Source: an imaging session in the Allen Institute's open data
# Serotonin axons keep signalling while a motor cortex neuron stops earning water

For twelve minutes, one neuron in a mouse's motor cortex earned water on almost every trial. Then the task was made harder, rewards nearly stopped, and the neuron became less active just when more was needed. Among the cortical cells ran serotonin axons from the brainstem, recorded at the same time. Serotonin has been linked to both reward and persistence, so these axons might have been expected to single out the water and to fade with failure.

Their fast signals did neither. The axons responded to licking without water as strongly as to drinking, and they kept answering the start of a trial through a quarter of an hour of almost unbroken failure. The cortical neuron held a surprise too. Its largest burst usually came after the water had been delivered, when firing could earn nothing, and that burst doubled during training.

## The circuit and the task

The upper layers of motor cortex combine sensory and long-range input and pass the result to deeper cells that command movement. They also receive thin, branching axons from serotonin neurons of the raphe nuclei. Recordings in the dorsal raphe show that these neurons respond to rewards (Li et al., 2016) and to outcomes that are either better or worse than expected (Matias et al., 2017). Stimulating them makes mice work longer at a failing water source (Lottem et al., 2018). Such results leave open which message reaches a particular patch of cortex.

In this water-restricted adult female mouse, cortical neurons carried a red calcium indicator. Serotonin neurons carried a green one, targeted to their axons and delivered by a virus injected at the position of the dorsal raphe. The field was about 0.55 mm wide and nominally 100 µm deep in primary motor cortex, around the top of layer 2/3. It held 96 identified cell bodies, of which 55 were clearly active. The axons were faint, so their signal is pooled over 33 stretches of fibre, which may belong to only a few parent neurons. Activity is given as the percentage rise in fluorescence above baseline (ΔF/F). In the axons it reports calcium, which is only a proxy for serotonin release.

One cell, the conditioned neuron, controlled a motorised spout. Each trial began with the spout withdrawing and, 0.2 seconds later, a tone. Whenever the cell's fluorescence exceeded a threshold, the spout stepped closer, and brighter signals moved it faster. If it arrived within ten seconds, a lick released water, and the next trial waited until the cell fell quiet. Mice typically learn this task within minutes, raising the conditioned neuron's activity more than that of its neighbours (Daie et al., 2026, preprint). How much earlier practice this mouse had is unknown.

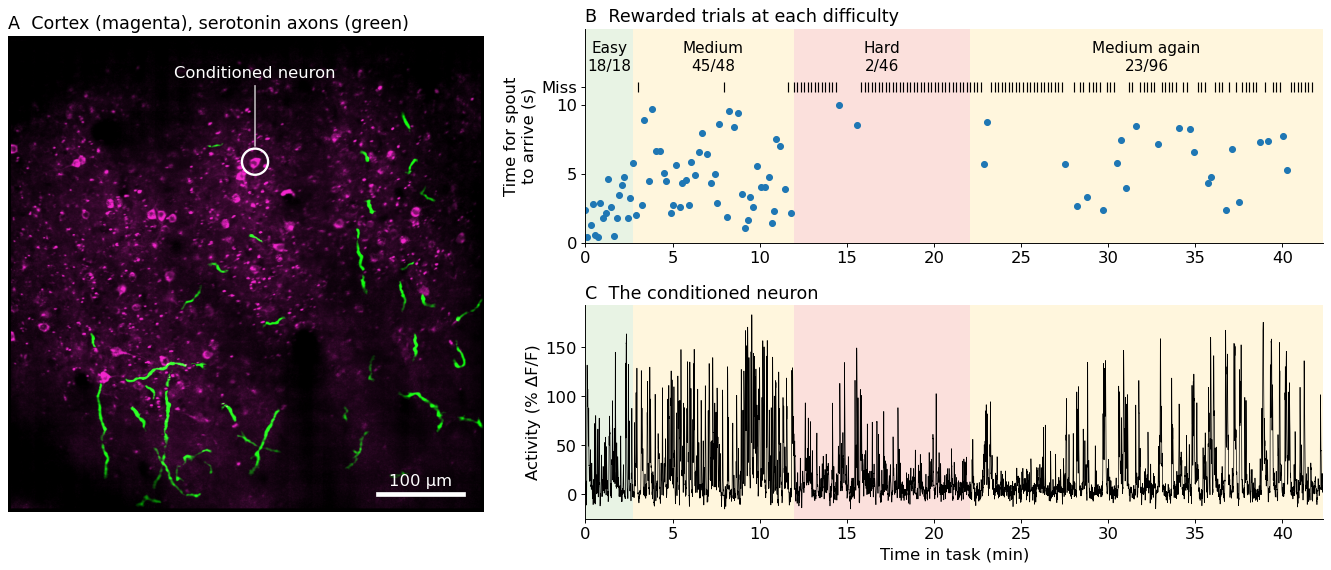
Panel A shows the neurons with the axon fibres picked out in green. Panels B and C follow the 208 trials, which took 42 minutes. At the initial easy setting, the neuron earned water on 18 of 18 trials. The spout was then made about five times less sensitive, and the neuron still earned 45 of 48, though the median approach lengthened from 2.2 to 4.5 seconds. A further 2.5-fold cut left 2 successes in 46 trials. Restoring the medium setting brought only 23 in 96.

All the measurements below come from this one session. The proposed mechanisms are interpretations, since no cell or pathway was stimulated or silenced.

## What the serotonin axons carry

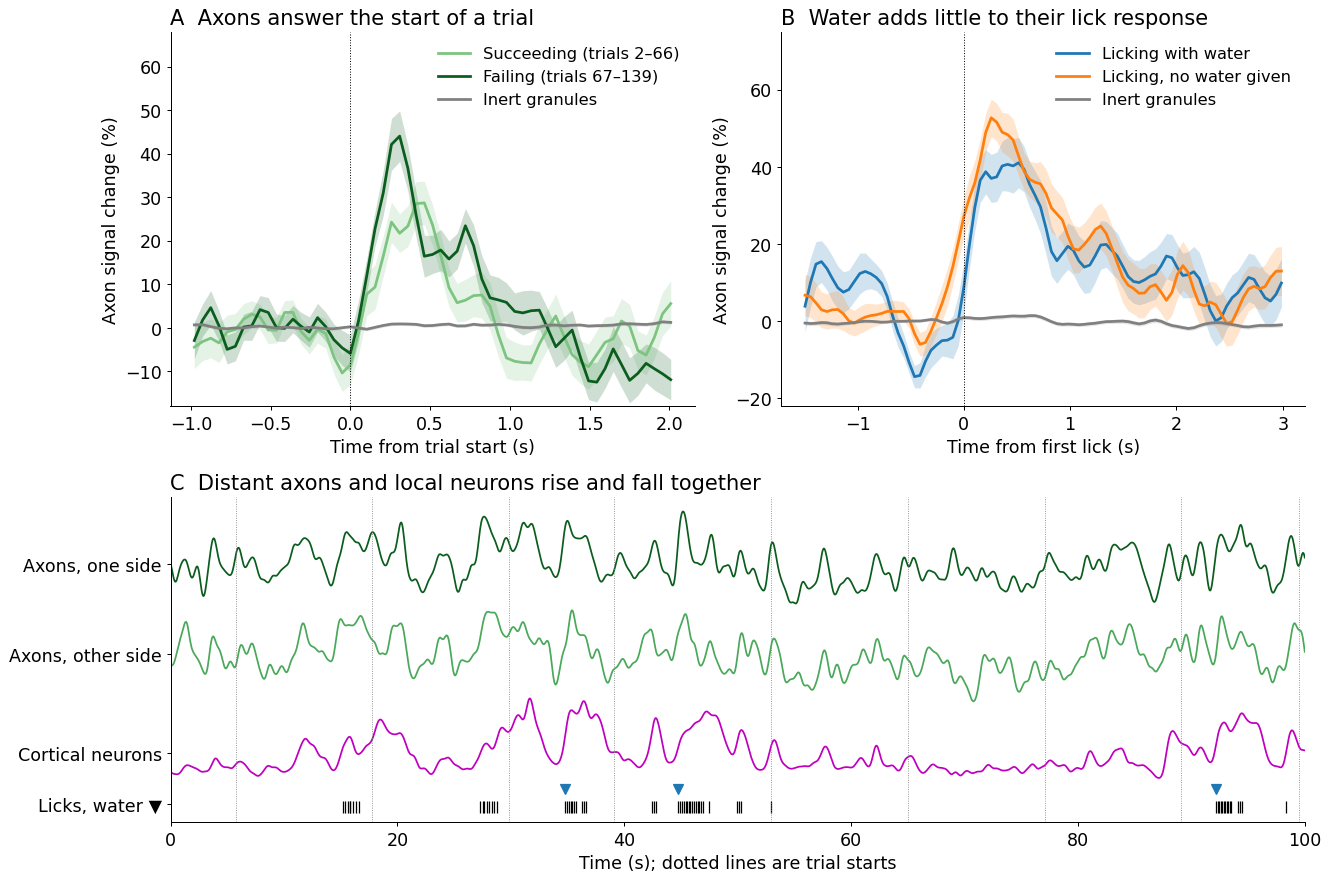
**1. The axons announce the trial, whether or not trials are paying.** Their signal began to rise about 0.1 seconds after the spout started to withdraw, peaked near 0.3 seconds and was gone by one second (panel A; shading is the standard error). Around the peak it averaged 26% above the preceding level. Of 19 stretches of fibre bright enough to judge singly, 12 rose reliably and none reliably fell.

The response was 22% while the mouse was succeeding. It was 29% over the next 73 trials, of which only four were rewarded, a difference within chance. It was no larger on the later trials that would succeed than on those that would fail. When the ten seconds ran out on a failed trial, the axons neither rose nor dipped (2 ± 3%), although the mouse may have had no way to notice that moment.

The response is unlikely to be an optical accident. The whole green image brightened slightly as each trial began, perhaps from stray light, but the axon signal is the rise above that local background. Measured the same way, inert fluorescent granules changed by about 1%. Extra sideways movement of the brain averaged under 0.1 µm, and less than 1% of the red signal leaked into the green.

A signal predicting water should have shrunk as the chance of water fell from 95% to 5%. This one behaves more like an alert, probably driven by sensory or arousal inputs to the raphe. It could also accompany a small orienting movement that the start of each trial provokes.

**2. The axons respond to the start of licking, and water adds little.** When the first lick of a bout released water, the axon signal rose by 38 ± 6% (39 bouts). When a bout released none, it rose by 45 ± 4% (49 bouts; panel B). Over half the dry bouts followed a reward, but leftover drops are an unlikely explanation, because those that came before any reward in their trial gave 52%. Water arriving in a bout already under way added no reliable further rise (16 rewards).

Dry bouts were much shorter, typically three licks against eleven, and during a drink the signal halved within a second while the tongue kept going. The axons thus mark the attempt to drink more than the amount of licking. That is compatible with the reward responses known from the raphe, since collecting a reward involves both movement and expectation. Either could be the driver here, as a mouse presumably licks because it expects water.

**3. The axons share a signal with the cortex around them, and give the conditioned neuron no special place.** Fibres about 300 µm apart, possibly branches of the same neurons, rose and fell together with a correlation of 0.59 (panel C). The pooled axon signal followed the average activity of the cortical neurons at 0.64. Trial starts, licks, rewards and brain motion accounted for only part of this, and without them the two correlations were still 0.40 and 0.42.

The conditioned neuron's correlation with the axons was 0.23, against 0.22 for the median cell. Larger axon responses to a reward did not predict a larger increase in that neuron's activity on the next trial (correlation −0.06). The axons therefore showed no sign of a simple trial-by-trial teaching signal, although a broadcast signal could still permit learning at synapses marked in some other way.

The likeliest source of the coupling is a common drive from arousal and movement. Cholinergic and noradrenergic axons are known to carry such a signal across wide areas of cortex (Collins et al., 2023). These serotonin fibres may do something similar, and the correlation does not show that they drive the neurons.

## What the conditioned neuron does

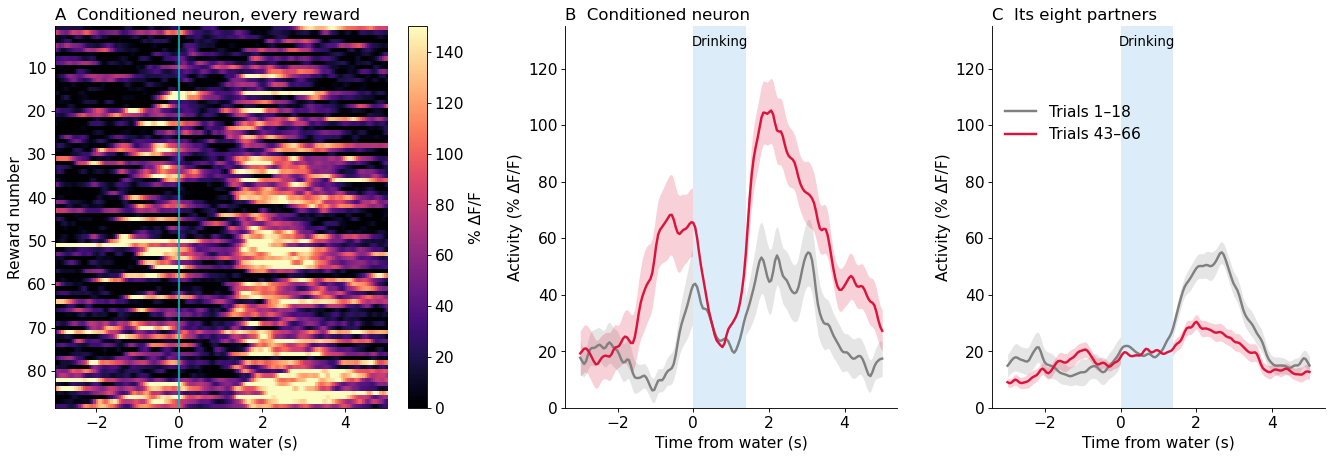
**4. The neuron fires, pauses for the drink, and then fires harder.** Its activity averaged 52% in the second before water, as expected of the cell that moves the spout. It fell to 24% during drinking and then climbed to 81% between 1.5 and 3 seconds after the water, when firing only delayed the next trial. This later activity exceeded the earlier on 65 of 88 rewards. It began a median of 1.2 seconds after delivery and forms a sharp edge across trials in panel A. The pattern was the same with or without the glow of the surrounding tissue.

Unlike the axons, this cell clearly distinguished water from dry licking. At the same delay after the first lick, it reached 77% if water had come and 29% if it had not, or 38% after the longest dry bouts. The burst was not simply released by the end of licking either. Rewarded bouts ended at about 1.4 seconds, but longer bouts did not delay it.

The pause is only weak evidence of inhibition. New calcium rises were about as frequent during drinking as several seconds later, so the pause could be just a loss of excitation. Suppression was uncommon across the field. Four of 55 neurons, this one included, fell reliably between the approach and the drink, and three others dropped below their earlier level after it.

The fixed delay suggests a stereotyped act that follows the flow of water, which lasted 0.75 to 1 second. Swallowing, a jaw movement or a shift of posture would all fit. This is a guess, because only the tongue's contacts with the spout were available.

**5. The after-drink burst doubled, while the neuron's partners weakened.** Between the first 18 trials and trials 43 to 66, the burst grew from 47% to 92% (panel B; p = 0.003). This was the largest increase among the 55 neurons, even allowing for each cell's own variability. The eight cells that normally fire with it went the other way, from 48% to 27% (panel C), which argues against a general rise in arousal or brightness.

During the scarce rewards later in the session, the partners recovered to 47%. Their decline may therefore have been adaptation to frequent water. The conditioned neuron kept its gain, at 98%, even after the long run of failure, though the last 14 drinks were also slightly larger.

Its useful activity grew at least as steeply, from about 25% to 65% in the second before water and from 10% to 23% over the whole approach (p = 0.1 for the latter). These changes are partly built into the task, because easy trials end as soon as a burst begins. The cell was also capable of much activity before training. It was active for 3% and 27% of two short recordings made beforehand, compared with 35% of the successful medium period.

Daie and colleagues also found increased activity after reward in conditioned neurons, and attributed it to activity lingering from the approach. In this cell it is a separate event, reaching about 70% even when the second before water was quiet. One possibility is that conditioning made the cell easier to excite, so that inputs unrelated to earning water also drove it harder. Another is that the mouse changed a movement that this cell happens to prefer.

## The surrounding circuit, and why performance collapsed

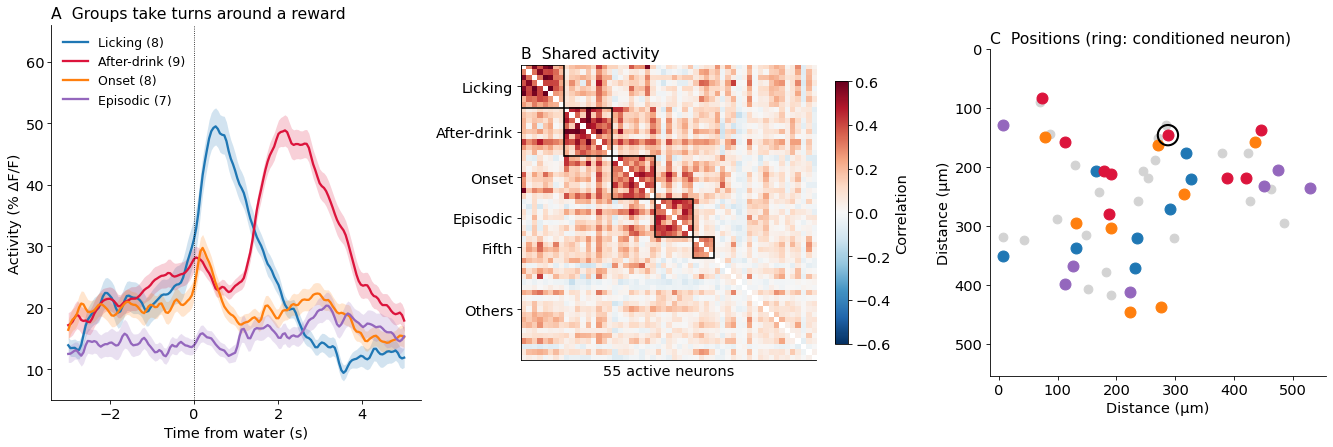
**6. Intermingled groups of neurons take turns, and keep their roles.** Of the 55 active neurons, 44 changed their activity around reward: 24 rose during drinking and 22 afterwards, with some doing both. Shared fluctuations joined 36 neurons into five groups (panels A and B). An onset group of eight cells fired briefly at the start of a trial or a licking bout, peaking 0.2 seconds after water. It was the group most closely tied to the serotonin axons, with a mean correlation of 0.38. A licking group of eight peaked at 0.5 seconds and responded nearly as well without water. An after-drink group of nine, including the conditioned neuron, peaked at 2.2 seconds. Seven episodic cells took little notice of water but fired together in spells, one lasting 24 seconds. The fifth group had four cells and was more loosely bound.

Correlations within groups averaged 0.29 to 0.38, against 0.11 for all pairs. Distance made no difference: cells within 50 µm of each other correlated at 0.09, and cells over 300 µm apart at 0.11. The groups were interleaved across the field (panel C), and the conditioned neuron's four closest partners in activity lay 120 to 150 µm away from it.

The edges of the groups were not sharp, but the organisation was stable. Cells grouped together during the rewarded parts of the session still correlated at 0.25 during 14 separate minutes without licks at the spout, against 0.07 for other pairs. Of the 44 reward-modulated neurons, 39 kept their preference for the drink or its aftermath from before the collapse to after it. Shared long-range inputs, perhaps reinforced by selective local connections, probably hold these groups together.

**7. Failure redistributed cortical activity without shutting it down.** At the hard setting, the conditioned neuron burst half as often during the approach, and its activity there fell from 22% to 13% (p = 0.001). It reached 8% in the first 27 trials after the medium setting returned. The population as a whole showed no such fall at the hard setting, with 26 neurons decreasing and 29 increasing during the approach. Over that whole period licks at the spout almost ceased and all eight licking cells became quieter, while all eight onset cells and all seven episodic cells became more active.

The conditioned neuron could even be left out by its own group. Twice, with no water given, its partners sustained about 80 to 90% activity for 13 to 15 seconds, while it averaged under 30%. Whatever recruits that group does not need a drink, and does not automatically recruit the one cell that mattered.

The cortex also still registered the task. On later trials that followed a miss, 22 neurons responded to the trial's start. Few did so after a reward, early or late in the session, probably because leftover activity hid the response. The mouse, meanwhile, showed signs of inattention. On one of its two hard successes it left the spout untouched for 47 seconds, when its usual delay was 0.14 seconds. A reasonable reading is an awake animal that had shifted to other behaviour. Satiety may have contributed, though the decline began with the harder rule and the mouse went on to drink 25 more rewards.

**8. Much of the failure to recover lay in the cell's resting brightness.** The spout read raw fluorescence against a fixed threshold, and early on the cell rested just below that threshold, where even noise could move the spout. A model of the spout that reproduces 204 of the 208 outcomes shows how much this mattered. Resting fluctuations alone would have won every easy trial and roughly half of the early medium trials, but none in the final period.

By then the cell's resting fluorescence had sunk by 17%, compared with 10% in the typical cell, and its largest bursts had dimmed in proportion. With its earlier resting level restored, the same late activity would have won about 70 of 96 trials, instead of 23. Undoing only the shared dimming, probably bleaching and detector drift, would have given about 45. The cell's extra dimming could be a change of focus or a real loss of background firing. Weaker bursting mattered too, since its earlier activity would still have won over half the trials from the dimmer baseline.

Drift does not explain the initial collapse. With the resting level restored, the hard period would still have yielded only about one success. The activity that the neuron had produced just beforehand would have won roughly 30% of hard trials. The harder rule thus removed most of the rewards, and the cell's decline removed nearly all the rest.

## What this suggests about the system

In this patch of motor cortex, local groups of neurons carried the specifics: the start of an action, the licking, and the aftermath of a drink. The serotonin axons carried something more general, a brief and widely shared signal that something was happening or being attempted. The conditioned neuron changed its strength while keeping its place in the local sequence.

Whether serotonin had a part in the collapse remains open. The axons' fast responses clearly survived, but a slow change in their background level could have been missed. During the hard period, axons on one side of the field dimmed by 22% while those on the other brightened by 6%. The inert granules brightened by 10% over the same time, so a small shift in focus could explain the disagreement.

